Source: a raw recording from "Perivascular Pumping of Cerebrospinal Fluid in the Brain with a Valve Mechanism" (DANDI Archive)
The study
The authors image penetrating branches of the middle cerebral artery in living mice, at two depths (0 and 100 µm), and stimulate the whiskers with air puffs to study functional hyperemia, the blood-flow response to neural activity. They ask how arterial wall motion could move cerebrospinal fluid along the spaces around these vessels.

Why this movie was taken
It is one of many recordings in the collection, not chosen for what it shows, and may be uneventful. Female C57BL/6JRj mouse 314, 87 days old, recording 8, at 100 µm (depth from the session name; the file's stock description says 0 µm). One grayscale panel: FITC dye in the blood makes vessel lumens bright, so their width reports diameter; the fluid spaces are not labelled. The round profile near the centre is the penetrating artery in cross-section, with other vessels around it. Baseline 0-30 s, air puffs 30-60 s (protocol timing), no stimulus 60-89 s. Each of the 178 frames averages 57 raw frames (0.5 s), so heartbeat pulsation is not resolved. Fixed contrast, gamma 0.8, enlarged 3x; no motion or bleaching correction. Comb-like edges are a scan artefact. Scale not recorded; the view may be rotated or mirrored.

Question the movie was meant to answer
Does the diameter of the artery at this depth change around the whisker stimulation, and if so, when and how?

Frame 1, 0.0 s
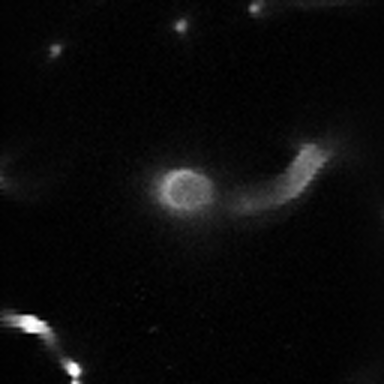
A penetrating artery carries blood from the brain surface down into the cortex, and here it is cut across 100 µm below the surface. Its wall is a single endothelial layer wrapped by smooth muscle, which holds a resting tone; neither is labelled, so the FITC-filled lumen stands in for the wall's position. When whisker deflection activates barrel cortex, neurons and their partners are known to release dilator signals, and endothelium conducts some of them along the vessel. The muscle relaxes, the lumen widens and flow rises over about a second or more. That outward wall motion could squeeze fluid in the surrounding, unseen perivascular space, which is why diameter is the key reading.

At this first moment of baseline the artery is open and nearly round. A bright crescent lines only the margin away from a curved neighbouring vessel; the facing margin is no brighter than the dim core. Red cells exclude the dye, so the crescent may be plasma beside an off-centre red-cell stream, but a tilted vessel shaded by blood above it could look the same. The curved vessel fades as it nears the artery, so it probably tilts out of the focal plane; it may be a branch, but no junction is visible. Small spots and the narrow, very bright segment at the field's edge are probably capillaries, the latter perhaps rich in plasma. One frame cannot tell how much tone the artery holds.

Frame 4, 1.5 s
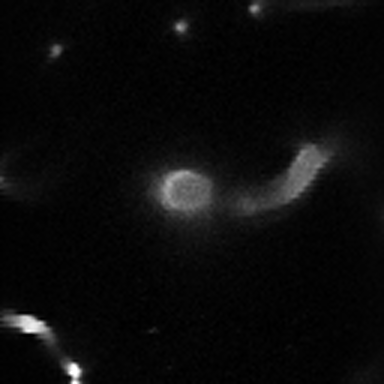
The artery holds its resting calibre over these first 1.5 s. Its lumen outline shifts no more than it flickers from one frame to the next, so the smooth muscle is probably keeping a steady balance between intraluminal pressure and contraction. Resting cortical arteries elsewhere show slow spontaneous oscillations, often near 0.1 Hz, but this stretch covers only a fraction of such a cycle and cannot rule them out.

The bright crescent and dimmer core persist, so they are not a chance arrangement of cells, since each frame blends many passing cells; a lasting off-centre red-cell stream or a fixed tilt of the vessel would both do this. The very bright capillary also keeps its pattern. Its dim stretch between two bright parts stays in place, so it is more likely a bend out of the focal plane, or possibly a lodged cell, than a red cell passing through. Slight brightness changes there are too small to read as altered flow.

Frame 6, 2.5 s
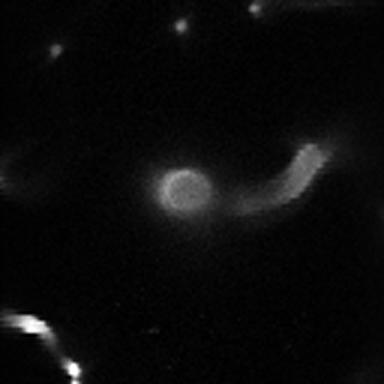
The artery shows no convincing dilation or constriction between 1.5 and 2.5 s, so its smooth muscle is probably still holding resting tone. The lumen looks very slightly fuller at 2.5 s, but its rim also softens and the near end of the curved vessel fades. When neighbouring vessels change together like this, a small shift of the brain in depth is more likely than muscle relaxation, because it would bring a slightly different level of each vessel into focus.

The artery's bright margin remains strongest on the side away from the curved vessel. A cell-poor plasma layer could still explain it, but that asymmetry suggests the red-cell stream may run off-centre or the artery may be slightly tilted. The edge capillary brightens modestly while keeping its dim stretch, which still favours a fixed bend or a lodged cell over a passing one.

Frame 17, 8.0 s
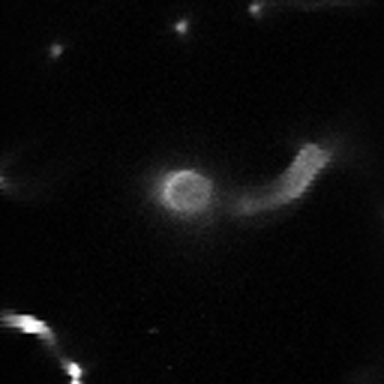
The artery shows no sustained change of calibre between 2.5 and 8.0 s, so its smooth muscle is probably still holding resting tone. The lumen looks slightly narrower at 8.0 s, mainly because its margin on the side away from the curved vessel sits further in, but that margin moves in and out over the interval rather than drawing in steadily. A weak spontaneous fluctuation in tone could do this, yet the rim also sharpens and the near end of the curved vessel reappears, undoing the combined softening seen at 2.5 s. That reversal favours small brain movements through the focal plane, though a slight constriction cannot be excluded.

The recording now spans most of one 0.1 Hz cycle without a clear large swing, so any slow vasomotion here is probably weak. The edge capillary's dim stretch has lasted 8 s, which further favours a fixed bend over passing cells.

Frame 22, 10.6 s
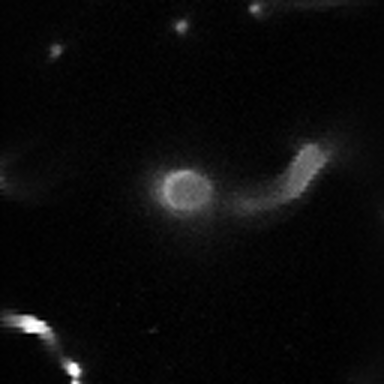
The artery keeps its resting calibre through 10.6 s, so its smooth muscle is probably still balancing blood pressure with steady tone. The slightly narrower lumen at 8.0 s does not develop into a constriction: the margin away from the curved vessel returns outward by only about as much as it wavers between neighbouring frames. The recording now covers roughly one 0.1 Hz cycle without a large swing, although one cycle cannot exclude weak or slower vasomotion.

The curved vessel's near end dims again while its far segment stays clear, and the lower bright part of the edge capillary shifts slightly. With the artery nearly unchanged, these small differences fit slight tissue movement, with tilted vessels crossing the focal plane differently, better than a coordinated change in tone. The capillary's dim stretch persists, still favouring a fixed bend. This steady calibre provides a useful reference for the later whisker stimulation.

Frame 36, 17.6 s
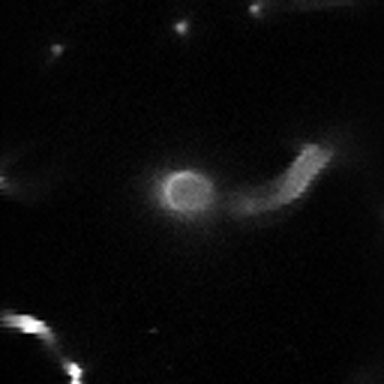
The artery still holds its resting calibre through 17.6 s, so its smooth muscle is probably keeping a steady tone. Both sides of the lumen end up displaced slightly in the same direction, whereas dilation or constriction would move opposite walls apart or together. The bright crescent stays on the side away from the curved vessel. With well over one 0.1 Hz cycle now recorded and no large swing, strong vasomotion at that rhythm looks unlikely here, though weak or slower changes remain possible.

The curved vessel's near end brightens, so its in-focus stretch reaches further round the bend toward the artery, but its clearest segment is no wider and even reads about 3% narrower. A nearby capillary spot also changes shape, and the capillary at the field's edge jumps sideways, so slight brain movement through the focal plane is the likely cause rather than local widening. The capillary's dim stretch persists, again favouring a fixed bend.

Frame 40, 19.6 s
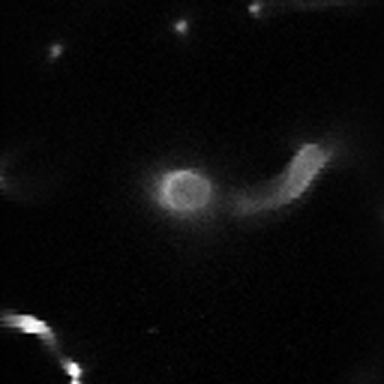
The artery keeps its resting calibre through 19.6 s, so its smooth muscle is probably holding the same steady tone. Both sides of the lumen move slightly in the same direction, away from the curved vessel, back toward where they sat before the jump at 17.6 s. This shared displacement points to brain tissue moving sideways, not to the arterial wall relaxing or contracting.

The curved vessel's near end fades while its clearest segment becomes about 7% wider over these 2 s, mostly by one margin moving out. The opposite changes at its two ends favour a tilted vessel crossing the focal plane at a slightly different level, though a small relaxation of its own wall cannot be excluded; the artery does not share it. The artery's bright crescent is still on the side away from that vessel, so the off-centre red-cell stream or slight tilt suggested earlier remains possible. The edge capillary also keeps its dim stretch.

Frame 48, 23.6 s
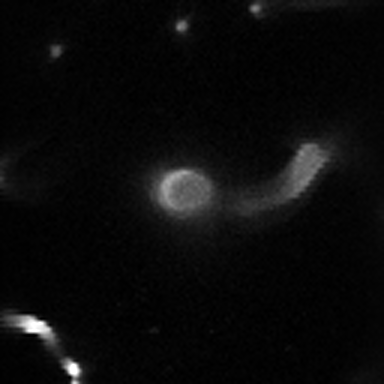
The artery probably makes a small spontaneous dilation before the scheduled whisker stimulation, as its smooth muscle briefly loosens its tone. The lumen steps wider at about 21.1 s and stays wider in every frame to 23.6 s, when it is about 4% above its baseline mean; its opposite margins sit further apart instead of shifting together. Frame-to-frame wavering is only about 1%, so this is more than flicker. Slow vasomotion or a brief change in the animal's state could produce it, but nothing here reports which.

The focal level is shifting too: the curved vessel's near end dims and the edge capillary's dim stretch fills in. Earlier in baseline such shifts went with a slightly larger lumen reading, so focus may supply part of the gain, perhaps half. The step began before that shift, however, so it cannot explain all of it. The curved vessel's clearest segment is not wider at 23.6 s, so no shared dilation is evident.

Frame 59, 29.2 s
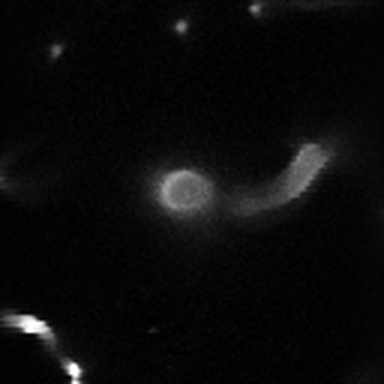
The artery reaches the end of baseline back at its resting calibre, its smooth muscle having probably regained the little tone it lost. The lumen, about 4% above its baseline mean at 23.6 s, narrows gradually to about 2% by 25 s and to the mean by about 28-29 s, less than a second before the scheduled air puffs. This completes one slow, low swing of roughly 7 s, so weak spontaneous fluctuation is present even though nearly three 0.1 Hz cycles have passed without a large regular oscillation.

The curved vessel's near end becomes clearer again and the edge capillary's dim stretch darkens, so the focal level also returns and may account for part of the narrowing. A later response to the whiskers would need to be a sustained separation of opposite arterial margins that exceeds this 4% swing.

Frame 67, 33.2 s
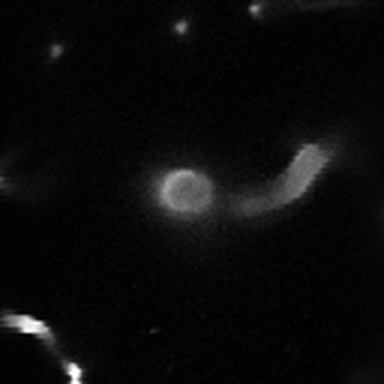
The artery may be starting to relax about 3 s into the scheduled whisker stimulation. Its lumen stays within about 1% of its baseline width through 32.7 s, then steps about 3% wider in the last half second, along both axes. That delay would fit neurovascular signals reaching smooth muscle and lowering its tone, although dilations of cortical arteries elsewhere often begin sooner.

The step is still no larger than the spontaneous swing near 23 s, and the edge capillary shifts, so the tissue is moving too. This time the capillary's dim stretch darkens and the curved vessel's near end brightens, a focal shift that went with a smaller, not larger, arterial reading in baseline, so focus is a poor explanation. The curved vessel's clearest segment also widens, by about 5% since just after 30 s, which hints that dilation is shared, although its tilt makes that width sensitive to focus. Continued separation of opposite arterial margins would be needed to confirm functional hyperemia.

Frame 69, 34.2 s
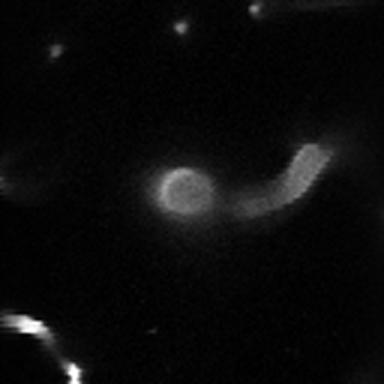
The artery is now probably dilating, about 4 s into the scheduled whisker stimulation. Between 33.2 and 34.2 s its lumen widens by roughly 5% along both axes, and the margins move outward on nearly all sides, first at 33.7 s and still at 34.2 s. The small capillary spots hold their positions, so sideways tissue movement cannot explain walls moving apart. This strengthens the tentative widening noted at 33.2 s and fits smooth muscle losing tone as neurovascular signals reach it, although those signals are not visible here.

The curved vessel also looks slightly fuller, particularly toward its bend. If it is an arterial branch, it may be relaxing too, but a small focal shift remains possible, because its dim near end also changes and the artery's lower rim softens. The artery's core stays dimmer than its brightest rim, so red cells probably still fill the stream. An outward wall could now be pressing on the unlabelled perivascular fluid, but how far the dilation will go is not yet clear.

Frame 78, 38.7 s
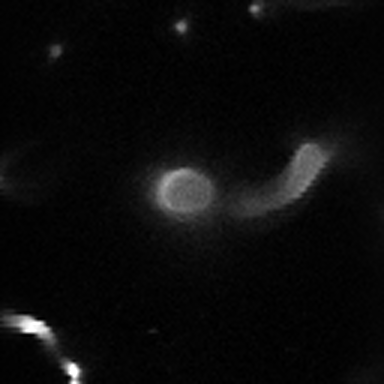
The artery reaches the peak of its dilation about 5 s into the scheduled whisker stimulation and then begins, slowly, to narrow. Its lumen is about 10% wider than baseline at 34.7-35.2 s, varies between 8 and 9% afterwards, and is just under 8% by 38.7 s. An early peak fits other work in awake mice, where arterioles peaked within the first 5 s of whisker air puffs (PMC9780254). The smooth muscle therefore loses tone quickly and may already be taking a little back while the puffs are scheduled to continue.

The curved vessel follows the artery: its clearest segment widens to about 12-13% above baseline by 35-37 s and still holds about 9% at 38.7 s. By then its near end and the edge capillary have returned almost to their baseline focal level, so focus is unlikely to produce either widening. This supports a shared arterial dilation, although no junction is visible. Most outward push on perivascular fluid probably came during the fast widening, at about 5% per second.

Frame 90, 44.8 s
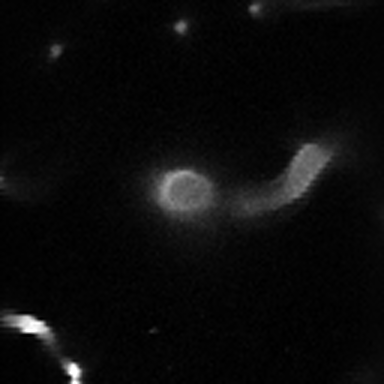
The artery loses about half of its dilation while the scheduled whisker stimulation continues, so its smooth muscle is probably regaining tone despite ongoing puffs. The lumen falls from just under 8% above baseline at 38.7 s to about 7% at 41.7 s and just under 4% at 44.8 s, along both axes and over many frames, so this is not frame-to-frame wavering. Weakening sensory drive as neurons adapt, or dilator signals fading after the initial burst, could explain it; neither is visible here.

The curved vessel does not narrow in step: its clearest segment stays roughly 7-9% wider than baseline. If it is a branch, it may hold its relaxation longer than the parent artery, though a tilted vessel's width is less reliable. The focal level stays close to baseline through most of this interval, which argues against drift as the cause of the artery's narrowing. At about 0.6% per second, the inward wall motion is far slower than the initial widening, so any return of perivascular fluid would be gentle.

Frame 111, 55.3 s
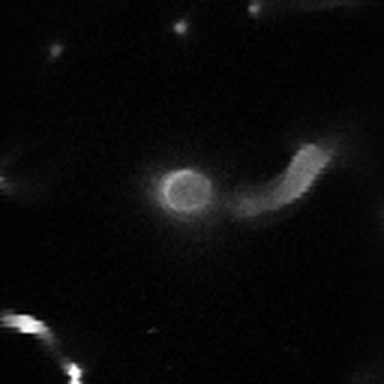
The artery returns almost to its baseline calibre while the scheduled air puffs are still running, so its smooth muscle has probably regained most of its tone. Its lumen declines from just under 4% above baseline at 44.8 s to about 2% by 49 s, and stays at roughly 1-2% through 55.3 s. Constriction therefore does not wait for the stimulus to end. In awake mice elsewhere, arterioles kept widening when air puffs lasted 30 s, helped by astrocytes (PMC9780254); this artery instead shows an early response that fades, as adaptation would produce.

The tissue drifts as well: the curved vessel's near end brightens and the edge capillary's dim stretch darkens and stays so. In baseline such a shift slightly reduced the arterial reading, so a remaining dilation of a few per cent could be hidden. The curved vessel's clearest segment still reads about 7-9% wider than baseline, so relaxation may persist there or drift may inflate its width. Any arterial wall movement now is slow and probably displaces little perivascular fluid.

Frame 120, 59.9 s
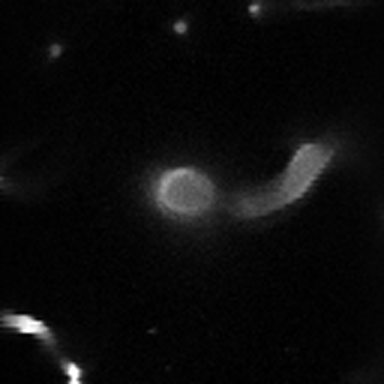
The artery dilates a second time in the last second or so of scheduled whisker stimulation, so its smooth muscle probably relaxes again after regaining most of its tone. The lumen stays within about 1-2% of baseline until 58.4 s, then widens at 58.9 s and reaches about 9% above baseline at 59.9 s, along both axes. Opposite margins move apart while the small capillary spots hardly move, so sideways tissue movement cannot explain it, and the focal level changes little over the rise.

The curved vessel's clearest segment widens at the same time, from about 7 to 15% above baseline, as a connected vessel sharing the relaxation would. The cause is unclear: renewed neurovascular signals, a spontaneous fluctuation, or a change in arousal or movement could each relax the muscle, and awake mice elsewhere tend to run at both the onset and the offset of whisker stimulation (PMC9780254). The rise begins before the scheduled stop, so it is unlikely to be a response to the puffs ending unless timing is off. It is about as fast as the first dilation, and could push on perivascular fluid as strongly.

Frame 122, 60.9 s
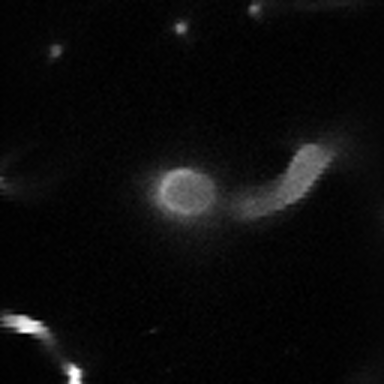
The artery stays dilated across the scheduled end of the air puffs, so its smooth muscle has probably not begun to regain tone. The second widening has levelled off: from 59.9 to 60.9 s the lumen rises only from about 9 to 10% above baseline, as wide as at its first peak. In other cortical arteries, calibre also outlasts the stimulus, because dilator signals must clear and the muscle must contract again; one second is too short to see that here.

The curved vessel stays wide too, with its clearest segment about 15% above baseline, so it still appears to share the dilation. Its near end brightens and the edge capillary shifts, so the tissue moves through the focal plane at the same time and may exaggerate the curved vessel's width; in baseline that shift slightly reduced the arterial reading, so it does not explain the artery. With the arterial wall nearly still, the outward push on perivascular fluid has probably paused.

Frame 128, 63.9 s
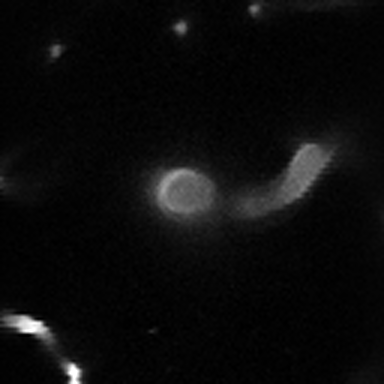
The artery remains dilated almost 4 s after the scheduled end of the air puffs, so most of its smooth muscle has probably not yet regained tone. From 60.9 to 63.9 s the lumen keeps nearly the same width along the axis toward the curved vessel, and both margins sit slightly further from that vessel, which fits tissue shifting sideways. Along the other axis the lower margin may draw in a little, but by no more than the wavering between neighbouring frames, so constriction is not established. A delayed recovery is plausible, because dilator signalling and muscle relaxation can outlast the stimulus.

The curved vessel's in-focus segment looks slimmer and its near end fainter, while the edge capillary's upper part shifts. These changes fit a small focal shift, although slight narrowing of the curved vessel remains possible. With the arterial wall almost still, there is little sign yet of the inward motion that would let perivascular fluid return.

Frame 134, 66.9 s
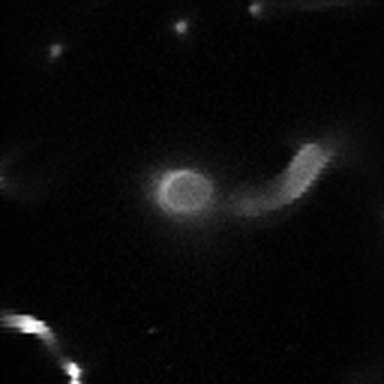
The artery is regaining tone about 7 s after the scheduled end of the air puffs. From 63.9 to 66.9 s its lumen shrinks from about 9 to 5% above baseline along both axes, frame after frame and well beyond the roughly 1% wavering between frames. Sideways movement would not bring opposite margins together, so smooth muscle contracting again as dilator signals fade is the likely cause.

The curved vessel's clearest segment also narrows, from about 13 to 9% above baseline, and its near end dims, while the edge capillary shifts back toward its baseline position. A connected branch regaining tone would narrow like this, but the returning focal level probably adds to the curved vessel's change. In baseline such a return made the artery read slightly larger, so it does not explain the artery's narrowing. The wall moves inward at a little over 1% per second, several times slower than it moved outward near 59 s, and would give perivascular fluid only a gentle return.

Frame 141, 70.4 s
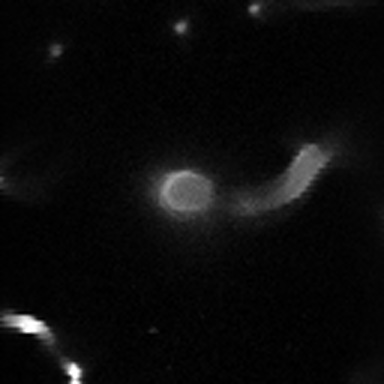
The artery keeps regaining tone until about 69 s and is close to its baseline calibre about 10 s after the scheduled end of the air puffs. Its lumen falls from about 5% above baseline at 66.9 s to under 2% by 69 s and hardly changes to 70.4 s. Together with the preceding decrease this makes a steady recovery, with smooth muscle contracting as dilator signals fade.

The curved vessel's clearest segment narrows with it, from about 9 to 3% above baseline, as a connected branch regaining tone would. The edge capillary's dim stretch darkens again while its bright parts stay in place, so a slight focal shift contributes and could exaggerate the last part of the artery's narrowing. Such gradual inward wall motion would let perivascular fluid return slowly, more gently than the late dilation near 59 s could have displaced it.

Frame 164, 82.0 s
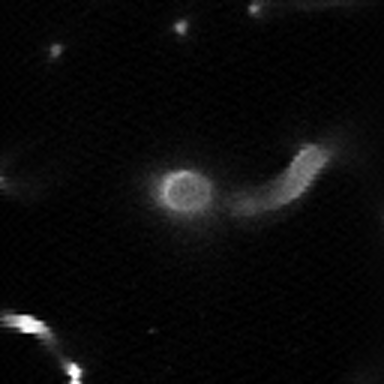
The artery has essentially returned to its baseline calibre and holds it from about 10 to 22 s after the scheduled end of the air puffs, so its smooth muscle has probably resumed its resting balance with blood pressure. Its lumen drifts the last 1-2% down to its baseline mean by about 72 s, then wavers around it by about 1%, with only a weak, brief fullness near 76-77 s. No third dilation follows once the scheduled puffs are over.

The focal level has not quite returned to where it was in baseline: the curved vessel's near end stays brighter and the edge capillary's dim stretch darker. A remaining arterial dilation of about 2% could hide in that offset, and the curved vessel's clearest segment still reads about 3-4% wider than at baseline. The fairly still arterial wall probably drives little slow perivascular fluid movement now; heartbeat-driven motion is not resolved.

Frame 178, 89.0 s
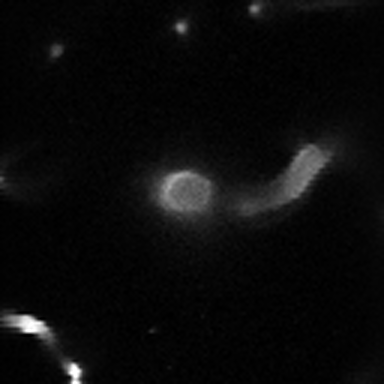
The artery ends the recording at its baseline calibre, within about 1% at 89.0 s, so its smooth muscle is probably holding the balance with blood pressure it reached after about 70 s. Small fluctuations come and go without a new dilation. The curved vessel's near end fades slightly and its clearest segment slims by about 1% while the artery hardly changes, which fits a slight focal shift better than shared constriction.

Over the whole movie, the artery relaxed about 3 s into the scheduled puffs, peaked about 10% wider at 35 s, and lost most of that dilation by about 49 s while the puffs were scheduled to continue. It dilated again by about as much from 58.9 s, stayed wide to about 64 s and recovered by about 70 s. Both outward movements were several times faster than the returns. The first fits functional hyperemia; one trial cannot separate the second from spontaneous or arousal-related dilation, and perivascular fluid movement remains an inference.

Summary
A penetrating artery sets blood supply to a cortical column by adjusting smooth muscle tone. When whisker deflection activates barrel cortex, dilator signals are known to relax that muscle. Here the FITC-filled lumen reports only the result. The artery held a nearly steady calibre in baseline, apart from a small swing of up to 4% at 21-27 s, part of which may be focus. About 3 s into the scheduled puffs it widened quickly, to about 10% above baseline at 35 s. It then narrowed slowly while puffs were scheduled to continue, to about 4% at 45 s and 1-2% from 49 to 58 s, so the muscle had regained most of its tone. It widened a second time from 58.9 s, again to about 10%, stayed wide to about 64 s, and was back near baseline by about 70 s. A bright crescent on one side of the lumen persisted throughout. In sleeping mice, slow diameter changes of penetrating arterioles are mirrored by the size of their perivascular spaces (PMC9941497), so these two fast outward movements and slow returns could move fluid too, but it was never visible here.

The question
Answered for this trial: the artery dilates twice, by about 10% each time along both axes, with its opposite margins moving apart. The first dilation begins at 32.7-33.2 s, peaks near 35 s and fades by about 49 s; the second begins at 58.4-58.9 s and recovers over about 64-70 s. Widening runs at about 4-5% per second, narrowing at 0.6-1.4%. Baseline varies by 1.5% (standard deviation), and the focal shifts during both dilations would, judged from baseline, slightly shrink the arterial reading, so they do not cause it; they could hide a 2-3% dilation late in stimulation and at the end. Another recording of this artery at this depth also dilates at about 33 s, which supports an evoked first response, whereas an artery of another mouse showed no clear response. Puff times come from the protocol, and behaviour is not recorded, so the cause of the second dilation stays open.

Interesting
First, the curved vessel dilates with the artery. Its clearest segment widens by about 12% at 35 s and 15% at 60-63 s, and it does so with each arterial dilation in the other recording of this site, suggesting a branch sharing the relaxation. It stays about 7-8% wide at 45-58 s when the artery has nearly recovered, so a branch may hold relaxation longer, or drift may inflate its width. Confidence is moderate for co-dilation, low for the lag. Depth stacks would test the connection.

Second, the artery widens again just before the scheduled stop. In two other recordings of this mouse, one at this depth and one at the surface, an artery also dilates around the stop, but at about 61 s, after it. A response to the puffs ending is therefore possible only if the timing here is off by a couple of seconds. Arousal or running is another candidate: awake mice tend to run at both the onset and offset of whisker stimulation (PMC9780254). The other recording of this artery also dilates strongly near 47 s, in mid-stimulation, which favours such irregular events. Recorded puff times, pupil and movement, with unstimulated trials, would separate these.

Third, the bright crescent stays on the side away from the curved vessel, about 1.7 times as bright as the core, while the facing margin is no brighter than the core, and the 10% dilations do not change this. If the curved vessel branches off, the red-cell stream may be skewed, giving the branch a different haematocrit. Confidence is low, because tilt or shading by blood above could produce the same asymmetry. Labelled red cells and line scans at several depths would test it.

